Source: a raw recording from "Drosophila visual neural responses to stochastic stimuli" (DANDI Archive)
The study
The authors image neurons of the motion-detection circuit in the optic lobe of living Drosophila viewing visual stimuli. They alter ion channel expression in single cell types to ask how input timing relates to the speed tuning of direction-selective T4 and T5 cells. Tm3 is an excitatory medulla input to T4.

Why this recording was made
It is one of many from individual flies, collected to compare Tm3 voltage responses in control flies and flies with RNAi against the calcium channel cacophony in Tm3. This is a female RNAi fly. The single greyscale panel shows two-photon fluorescence (930 nm excitation) of ArcLight in Tm3, which dims slightly on depolarisation. The clip lasts about 60 s: 195 frames about 0.31 s apart, each averaging 4 raw frames (2661-3440 of 8498). Times assume 13 Hz; the series header says 3 Hz, taken to be an error. Stimulus content and timing and the scale are not stored. Frames appear already motion-corrected, which can leave black margins or jumps; contrast is fixed, with 1 px smoothing and no bleaching correction. Stripes or uniform flicker are probably stray stimulus light. Averaging blurs fast signals, and voltage changes may be too small to see. The clip was not chosen for its content.

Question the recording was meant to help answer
Does reducing cacophony in Tm3 change the size or timing of its voltage responses to visual stimuli?

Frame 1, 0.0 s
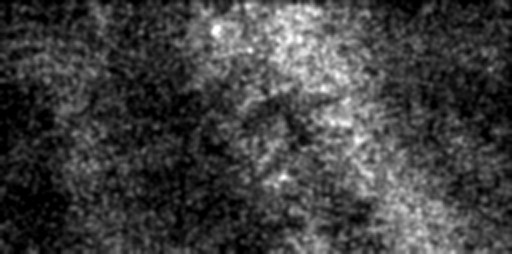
Tm3 neurons carry brightness increments (ON signals) through the fly's medulla, and here their membranes hold ArcLight, a voltage sensor that dims on depolarisation. From other work, each Tm3 collects signals over wide branches in medulla layers M1 and M5, spans several columns, gives output onto T4 in M10 and sends its axon on to the lobula (PMC5435463, PMC4496578). L1 is a major input: light hyperpolarises L1, which releases less inhibitory glutamate, so Tm3 depolarises, although GABA-gated channels and parallel routes also contribute (PMC6845231). Tm3 then excites T4 dendrites, probably with acetylcholine, and the relative timing of T4's inputs helps set direction and speed tuning. Cacophony is the pore-forming subunit of a Cav2-type calcium channel, best known for triggering transmitter release; it could also shape Tm3's own voltage, and RNAi against it in this fly tests that.

At this moment the Tm3 membranes show as a broad, curving band of patchy neuropil, probably overlapping arbors or terminals in one medulla layer, with small bright spots that may be varicosities or dense neurite clusters. A fainter strip on the far side could be another Tm3 layer, and the dark gaps hold little labelled membrane. I cannot separate single cells or name layers. Since brightness also depends on sensor amount and focus, one frame cannot say whether Tm3 is resting or responding.

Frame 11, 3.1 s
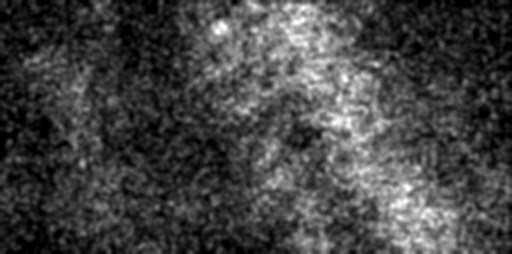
The Tm3 population shows no sustained, layer-wide voltage change over these 3 s. The main band, the fainter arbors on its inner side and the dim far strip all hold about the same average brightness, while their fine grain reshuffles from frame to frame as expected from photon noise. One compact spot at the inner edge of the band stays throughout, so it is probably a real varicosity or neurite cluster. Several of the other small spots I pointed out earlier come and go, and are better read as noise.

The fly is probably watching a changing screen at this time: light in the sparsely labelled areas, where Tm3 adds little, jumps by more than a tenth between some frames, as stray stimulus light would. A steady average does not mean the cells are silent, because 0.31 s frames would blunt brief graded depolarisations and hyperpolarisations of opposite sign would cancel. ArcLight loses about 30–40% for a 100 mV depolarisation in mammalian cells (PMC3842285), so a graded response could dim it by several percent. The effect of cacophony RNAi cannot be judged here.

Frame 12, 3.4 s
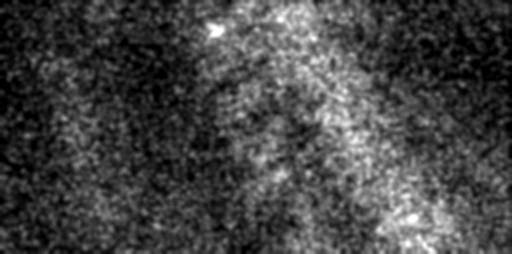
Tm3 gives no clear voltage response over this single 0.31 s step. The middle of the main arbor band looks slightly dimmer and smoother, and its brightest patches sit in different places. A dip could mean that some Tm3 cells briefly depolarised, since ArcLight dims when they do. But the change is no larger than the flicker between frames, and a slight shift of the brain or the focal plane would also rearrange the patches. I would not call it a response unless the same patch dimmed again and recovered.

The compact spot at the band's inner edge is still there, which supports my reading of it as a real varicosity or neurite cluster. The weakly labelled pocket between the band and the fainter inner arbors also persists, so it probably reflects how Tm3 neurites are arranged rather than their voltage.

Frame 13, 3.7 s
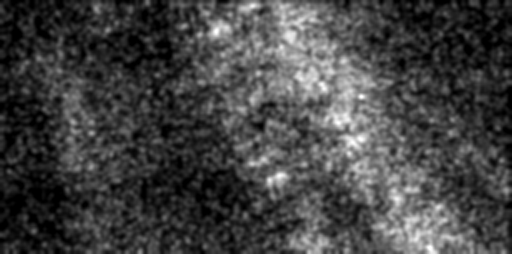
The Tm3 population again shows no voltage change that I can separate from noise: the main band's mean brightness stays level within 1% of that at 3.4 s. A few bright patches have returned in the middle of the band, but patches that do not line up between frames fit photon noise better than a brief depolarisation followed by repolarisation.

Spot size is a useful check here. The compact spot at the band's inner edge is about a tenth or more dimmer than before, while a second spot among the inner arbors looks brighter. So few photons come from one spot that its brightness wanders by 7–8% between frames, so a single-frame swing of this size needs neither a voltage change nor a focal shift. Both spots stay in nearly the same place, so the second is probably also a real varicosity or neurite cluster. Voltage is better read from the whole layer, where that noise averages down to about 2%.

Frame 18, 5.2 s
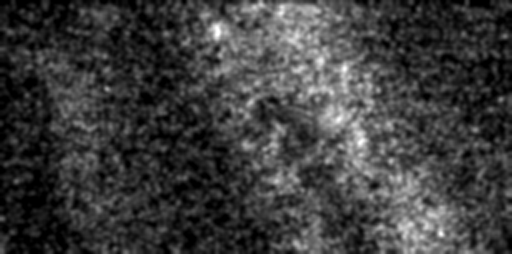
Tm3 gives its first clear layer-wide response here: the main arbor band dims by about 12% between 4.3 and 5.2 s, and the inner arbors by about 9%, which reports a depolarisation shared by many cells. Frame-to-frame noise in the band is only about 2%, and the sparsely labelled areas do not sink with it below their earlier level, so this is not a fall in stray light or a general loss of brightness.

The timing suggests a cause. Background light, probably from the screen, jumps about until 4.6 s and then settles as Tm3 dims. The flickering part of the stimulus has probably just given way to a steadier one, and Tm3 depolarises at that change.

The weakly labelled pocket looked shallower at 4.6 s because stray light rose across the whole field in that frame, not because Tm3 membrane filled it. Two bright patches in the band beside the pocket recur in nearly the same places and are probably dense clusters of Tm3 neurites or varicosities. Whether cacophony RNAi alters this response cannot be read without a control.

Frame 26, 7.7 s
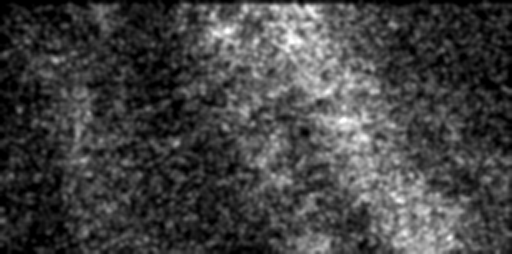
Tm3 holds its depolarisation for about half a second and then repolarises most of the way. The main arbor band is at its dimmest from 5.2 to 5.8 s and climbs back by about 12% by 6.8 s, after which it levels off. Meanwhile the background light stays nearly constant, so the recovery belongs to the labelled membrane and happens while the stimulus is probably steady. The inner arbors recover less clearly.

A peak that decays within about two seconds fits ON-pathway physiology: after a light step, the calcium signal of Mi1, L1's other main target, peaks and then falls to a plateau within 2 s (PMC6845231). Adaptation of Tm3's inputs, inhibition from neighbouring cells or Tm3's own potassium channels could produce the decay; the movie does not separate them.

The two mid-band patches follow the layer, weakest near 5.5–5.8 s and strong again at 6.5 s, on top of large single-frame noise. Their return to the same places supports stable clusters of Tm3 neurites or varicosities. The effect of cacophony RNAi remains unresolved without a control.

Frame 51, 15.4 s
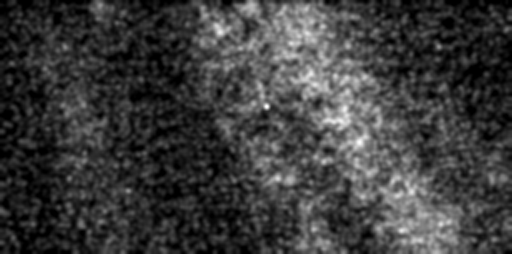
Tm3 goes through a second voltage cycle in these 7.7 s. The main arbor band stays somewhat dim until about 10 s, then brightens by roughly 6% to a plateau at 12–15 s, so the cells become more hyperpolarised. It then drops by about 12% between 14.8 and 15.4 s, and the inner arbors dim with it: a second shared depolarisation, about 10 s after the first.

The background repeats its pattern too. Stray light is calm to about 10 s, jumps about until about 15 s, then calms as Tm3 dims. Blocks of about 5 s of flicker and 5 s of steadier light would explain this, with Tm3 more hyperpolarised on average during flicker and depolarising when it stops. A repeat at the same point in the cycle makes focus or noise an unlikely cause.

A very sharp bright point among the inner arbors at 15.4 s appears in that frame only and is probably a detector or photon-noise event. At 14.2 s a thin, slanting streak lies in the weakly labelled pocket and is probably a Tm3 neurite, since it stands out on average over the interval; its loss at 15.4 s is within photon noise.

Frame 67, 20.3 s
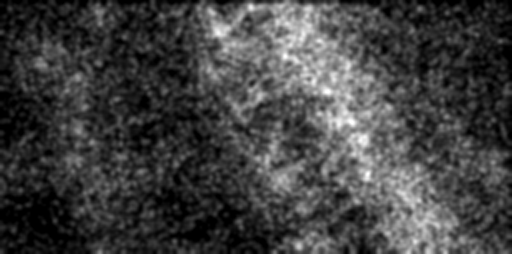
Tm3 partly repolarises after its second depolarisation and then shifts the other way. The main arbor band is dimmest at 15.4–15.7 s, recovers by about 6% by 17 s and holds a lower plateau to about 19.4 s, so the cells stay mildly depolarised while the background light is calm. By 20.3 s the band has brightened by about 8%, which reports hyperpolarisation, as the stray light becomes uneven across the field again. Peak, plateau and return at the next flicker block match the first cycle.

This cycle also explains the mid-band patches: they look smoother and weaker while the layer is depolarised, and bright again at 20.3 s. No change of depth is needed.

A thin slanting process in the weakly labelled pocket is visible at 17.8 and 18.8 s and stands out on average over the interval. It is probably a stable Tm3 neurite among the inner arbors, and its patchy visibility in single frames fits photon noise. Single sharp points at 16.3 and 18.8 s lie outside the dense arbors and do not persist, so they are probably detector or photon noise.

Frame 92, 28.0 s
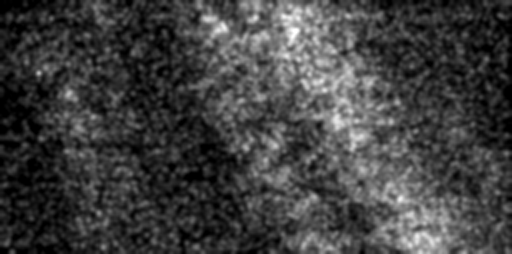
Tm3 completes a third hyperpolarised phase and depolarises again. The main arbor band stays bright from 20.3 to about 25 s, while stray light flickers in the background. Between 24.9 and 26.2 s the band dims by about 9% and the inner arbors by about 6%, and the band is still near its lowest level at 28.0 s, when the background has been calm for about 3 s. The cells are therefore depolarised for longer this time than after the first two flicker blocks, when they had partly recovered within about 2 s.

This third depolarisation comes about 10 s after the second, which strengthens the link to a repeating stimulus. The mid-band patches are weak at 26.8 and 28.0 s for the same reason: they belong to a layer that is dimmer as a whole.

The slanting process in the weakly labelled pocket is partly visible at 24.0 s and stands out on average over the interval, which supports a stable Tm3 neurite. The compact inner-edge spot stays in place, and its frame-to-frame swings are no larger than photon noise. One fly's responses cannot show whether cacophony RNAi altered them.

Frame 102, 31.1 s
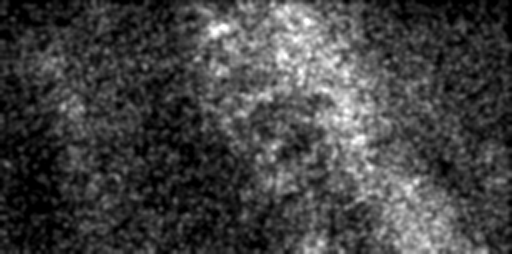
Tm3 repolarises over these 3 s. The main arbor band is dim at 28.0–28.3 s, brightens by about 10% by 29.2 s, slips a little near 30 s and is bright again from 30.5 s. The background stays calm until about 30.8 s and becomes uneven after that, so part of the recovery comes before the next flicker block seems to begin. Tm3 therefore repolarises partly on its own under steady light, as after the first block.

The return of the mid-band patches from 28.6 s follows the layer as a whole, so it reflects this voltage change together with photon noise rather than a focal shift.

A thin, bright rim of Tm3 membrane borders the weakly labelled pocket, running from the inner arbors toward the main band, and is well defined at 31.1 s. It stands out on average over the interval and is probably one or more stable neurites joining the two arbor regions. Blank margins at 29.5 and 30.2 s show that the brain was moving slightly in the image plane. The cacophony RNAi effect remains unreadable without a control.

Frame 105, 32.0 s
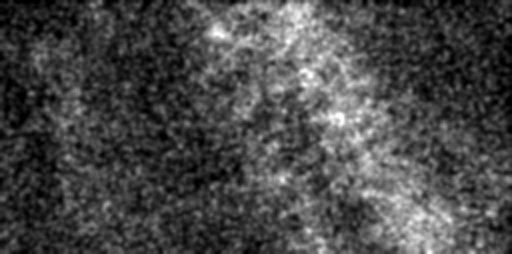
Tm3 stays in its more hyperpolarised state over this 0.9 s: the main arbor band remains bright, with only frame-to-frame variation, and the inner arbors, faint far strip and compact inner-edge spot all persist. The background light jumps between 57 and 65 units from frame to frame, so the fly is probably viewing the flickering part of the stimulus. Tm3 should be receiving rapid ON and OFF signals, but 0.31 s averaging leaves only their mean.

The membrane rim around the weakly labelled pocket is strong at 31.1 s and looks more broken by 32.0 s. Its contrast falls by about a quarter but stays above its usual level, a change within photon noise. A mature Tm3 neurite would not be expected to retract in under a second, so the rim probably persists, although one neurite or several remains open.

Two compact mid-band patches stand out at 32.0 s. Each is about 15% above its own average, roughly twice the single-frame noise, so this alone does not show separate voltage changes in those Tm3 cells.

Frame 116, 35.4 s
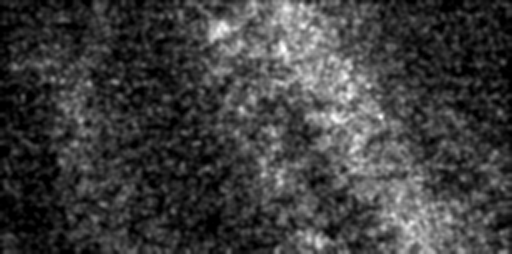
Tm3 stays hyperpolarised for most of this interval and then begins its fourth shared depolarisation. The main arbor band is bright to 34.8 s while stray light flickers strongly in the background. It then dims by about 11% by 35.4 s, and the inner arbors by more than a tenth, as the background settles. The onset again comes about 10 s after the previous one and within one or two frames of the change in stray light.

Some of the last frames' fall in the inner arbors is lost stray light, but the band loses several times more brightness than the background does, so Tm3 membrane itself has dimmed.

The mid-band patches follow the layer. The one beside the weakly labelled pocket and its neighbour at the end of the pocket's rim are both at or above their usual brightness to 34.2 s, and both are weaker at 35.4 s. Both are probably stable clusters of Tm3 neurites or varicosities. The rim looks broken in single frames but stands out on average over the interval, so it remains a real Tm3 structure.

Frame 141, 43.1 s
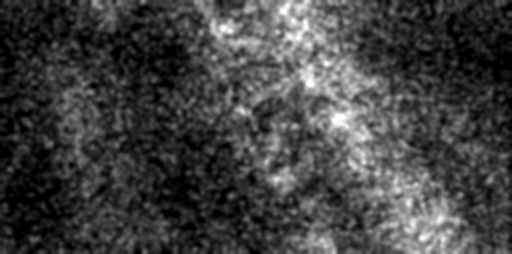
Tm3 reaches the peak of its fourth depolarisation and returns to the hyperpolarised state in these 7.7 s. The main arbor band is dimmest at 35.7 s, about 14% below its level a second earlier, recovers by about 8% by 36.3 s and then stays mildly dim to 39.7 s while the background is calm. From 40 s the stray light flickers again and the band brightens by about 6%, reaching its bright level by about 41.2 s. The fast partial recovery and lasting mild depolarisation under steady light resemble the earlier cycles.

The mid-band patch beside the weakly labelled pocket is strongest at 43.1 s, well above what the layer's rise explains; one frame of photon noise on top of that rise probably accounts for it. Its return supports a stable cluster of neurites or varicosities.

At 43.1 s the pocket's rim arcs from the inner arbors toward the band, ending near a second bright patch. The rim keeps its average contrast through the interval, so it is probably Tm3 membrane that is always in view. The blank margin at 36.6 s marks a small corrected movement. The cacophony RNAi effect is still unreadable.

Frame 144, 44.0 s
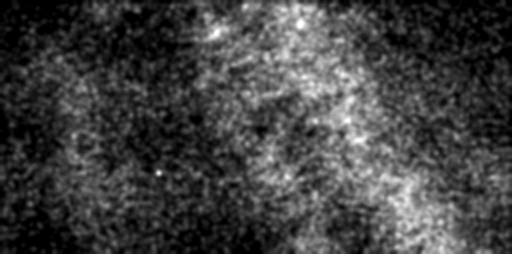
The Tm3 population stays in its brighter, more hyperpolarised state over this 0.9 s, with no shared voltage change beyond frame-to-frame variation. Its mid-band clusters fade at different times: the patch at the end of the pocket's rim is strong until 43.4 s and back at its usual level from 43.7 s, while the patch beside the pocket stays bright through 43.7 s and then drops by about a fifth at 44.0 s. A third, farther along the band, is distinct at 43.7 s and weaker at 44.0 s.

Staggered depolarisation of neighbouring Tm3 cells could dim ArcLight in this order, but single patches vary by 5–7% between frames from photon noise alone, and the layer as a whole does not dim. Noise remains likelier. A short segment of the rim is visible at 44.0 s, consistent with a stable Tm3 neurite. Sharp points at 43.7 and 44.0 s, in different places within the sparsely labelled gap, are probably detector or photon noise. The cacophony RNAi effect remains unreadable.

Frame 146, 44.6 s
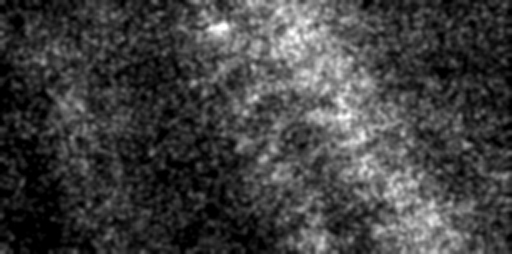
The Tm3 population still shows no layer-wide voltage change over this 0.6 s: the slight fall of the main arbor band at 44.6 s is within frame-to-frame variation. The mid-band patch beside the weakly labelled pocket brightens at 44.3 s as a row of bright spots and is weaker again at 44.6 s.

A rise and fall from one frame to the next could be a brief hyperpolarisation, since ArcLight follows voltage within tens of milliseconds in other cells (PMC3842285). However, the swing is about what photon noise gives in so small an area, and neighbouring membrane does not follow it, so noise is likelier.

The patch at the end of the pocket's rim stays near its usual level, so the clusters still do not vary together. The compact inner-edge spot is strong at 44.6 s, within its usual scatter, while the sharp point in the sparse gap is gone by 44.3 s, as expected of noise. The effect of cacophony RNAi remains unreadable.

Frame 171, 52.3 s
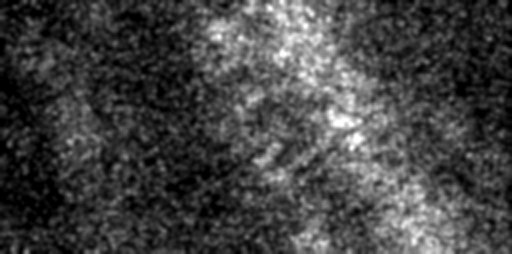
Tm3 passes through its fifth cycle in these 7.7 s. The main arbor band dims by about 7% between 44.9 and 45.8 s, which reports a shared depolarisation, as the background light calms. It stays mildly dim to 49.5 s, about 6% below the brightest level of the interval, and brightens again from 49.8 s, mostly in step with the return of stray-light flicker. The depolarisation has a smaller peak than the earlier ones, but its timing, about 10 s after the fourth, fits the same stimulus cycle.

The mid-band patches follow the layer. The patch beside the weakly labelled pocket and its neighbour farther along the band are both compact and bright at 52.3 s, so their joint brightening is partly the shared hyperpolarisation of the layer and partly single-frame noise. Their fixed places support stable clusters of Tm3 neurites or varicosities.

The pocket's edge looks sharper at 51.1 s than at 52.3 s, but its average contrast is steady, which fits a stable structure. A sharp point at 51.1 s does not last and is probably noise.

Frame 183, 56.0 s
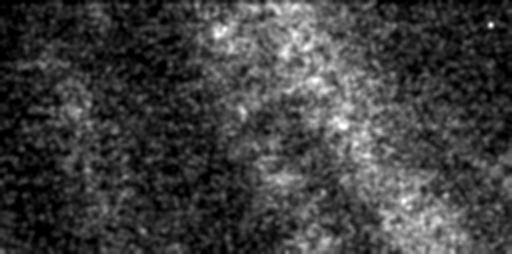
Tm3 stays hyperpolarised to 55.4 s and then begins its sixth shared depolarisation. The main arbor band is bright, with some scatter, while stray light flickers strongly, including a whole-field jump at 54.5 s that also lifts the unlabelled areas. It then dims by about 12% between 55.4 and 56.0 s, and the inner arbors by about 10%. The background changes little in those last frames, so the fall belongs to Tm3 membrane. This onset again follows the previous one by about 10 s.

The mid-band clusters vary separately before this. The one farther along the band is bright at 54.8 s and weak from 55.4 s; the one beside the weakly labelled pocket is strong at 55.4 s and fades toward 56.0 s. Single-frame noise is large enough for such differences, so they are not good evidence for separate voltages in neighbouring Tm3 cells, while the later fading of the second joins the layer's dimming.

The compact inner-edge spot stays in place. Isolated sharp points at 52.9 and 56.0 s fall outside the dense arbors and are probably noise.

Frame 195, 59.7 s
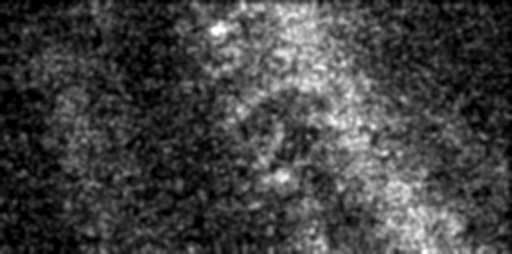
Tm3 recovers slowly from its sixth depolarisation as the clip ends. The main arbor band stays dim to about 57 s, then brightens by several percent toward 59.7 s while the background light remains calm, so the repolarisation again happens under probably steady light.

At 59.7 s the pocket's rim arcs from the inner arbors toward the band, while a separate short, slanting segment inside the pocket leads to a bright inner-arbor patch. Both stand out when the minute is averaged, and in different places, so they are probably different, stable Tm3 neurites. The average also reveals fine, roughly parallel processes crossing the dark gap between the inner arbors and the far strip, as expected of Tm3 axons running from one medulla layer to the next.

Across the minute Tm3 depolarised six times, about 10 s apart, dimming the band by 6–10% within about a second and usually easing to a smaller dimming afterwards. These are real population responses in a cacophony RNAi fly. Without the stimulus record and matched control flies, they cannot show whether the knockdown changed their size or timing.

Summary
Tm3 neurons relay brightness increments from L1 to T4: when L1 hyperpolarises in light, Tm3 is released from glutamatergic inhibition, with help from GABAergic and parallel routes (PMC6845231), depolarises and excites T4 dendrites (known from other work). Here ArcLight in Tm3 membrane should dim on depolarisation.

The Tm3 population responded rhythmically. Six times, about 10 s apart (near 5, 15, 25, 35, 45 and 55.7 s), the main arbor band dimmed by 6–10% (mean 8.6%) within about a second. It then usually eased to about 5% below its earlier level and brightened again. The inner arbors dimmed by about 7% and the far strip by about 4%. The unlabelled areas kept the same mean, the labelled structures stayed in place, and the dimming followed the labelled membrane, so stray light, movement or focus does not explain it. A shared depolarisation is the simplest reading.

Stray light gives a likely trigger. It flickers in blocks of about 5 s and is calm for the next 5 s; Tm3 depolarises as each flicker block ends and is more hyperpolarised, on average, during flicker. The stimulus itself was not stored, so this link is inferred. Fast responses inside the flicker blocks are averaged away at 0.31 s. Changes in single patches and neurites are mostly photon noise.

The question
Not answered, but the movie shows that Tm3 with cacophony RNAi still produces clear, repeated voltage signals, so the knockdown did not abolish them. Their size and time course are measurable (a peak within about 1 s and a plateau by about 2.5 s, on average), but there is no matched control. Two other RNAi flies in the dataset showed a 10 s cycle of similar size; two control clips showed none and a third was too unsteady to read. Those controls come from other points in longer recordings, where the stimulus may differ, so this is a lead and not a genotype effect. An answer needs stimulus-aligned averages at the full frame rate from the same layer and stimulus block in both genotypes, with knockdown confirmed.

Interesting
1. Tm3 appears more depolarised under steady light than during flicker of similar mean. Dark phases may inhibit Tm3 more than bright phases excite it, or flicker may recruit inhibition whose end lets Tm3 rebound. ArcLight's fluorescent protein is also pH-sensitive (PMC4603945), so a slow pH change could add to the plateau. Confidence: high for the cycle, low for the cause. Test: vary flicker contrast at fixed mean, block GABA receptors, and image a voltage-insensitive version of the sensor.

2. The response is uneven across Tm3: strongest in the main band, weaker in the far strip, and uncertain in the compact inner-edge spot (about 3.5%, within its scatter). Voltage may differ between compartments, or dim areas may hold more background and the spot more ArcLight inside the cell, which would not report voltage. Confidence: moderate for band over strip, low for the reason. Test: sparse labelling with recordings from single cells in each layer.

3. Averaging the minute shows fine, parallel processes crossing the gap between the inner arbors and the far strip, and a rim and a slanting neurite framing a weakly labelled pocket. The processes are probably Tm3 axons joining their arbors in different medulla layers. The pocket could hold other neurons, glia or trachea. Confidence: high for the structures, low for layer names and pocket contents. Test: a z-stack with layer and glial markers.

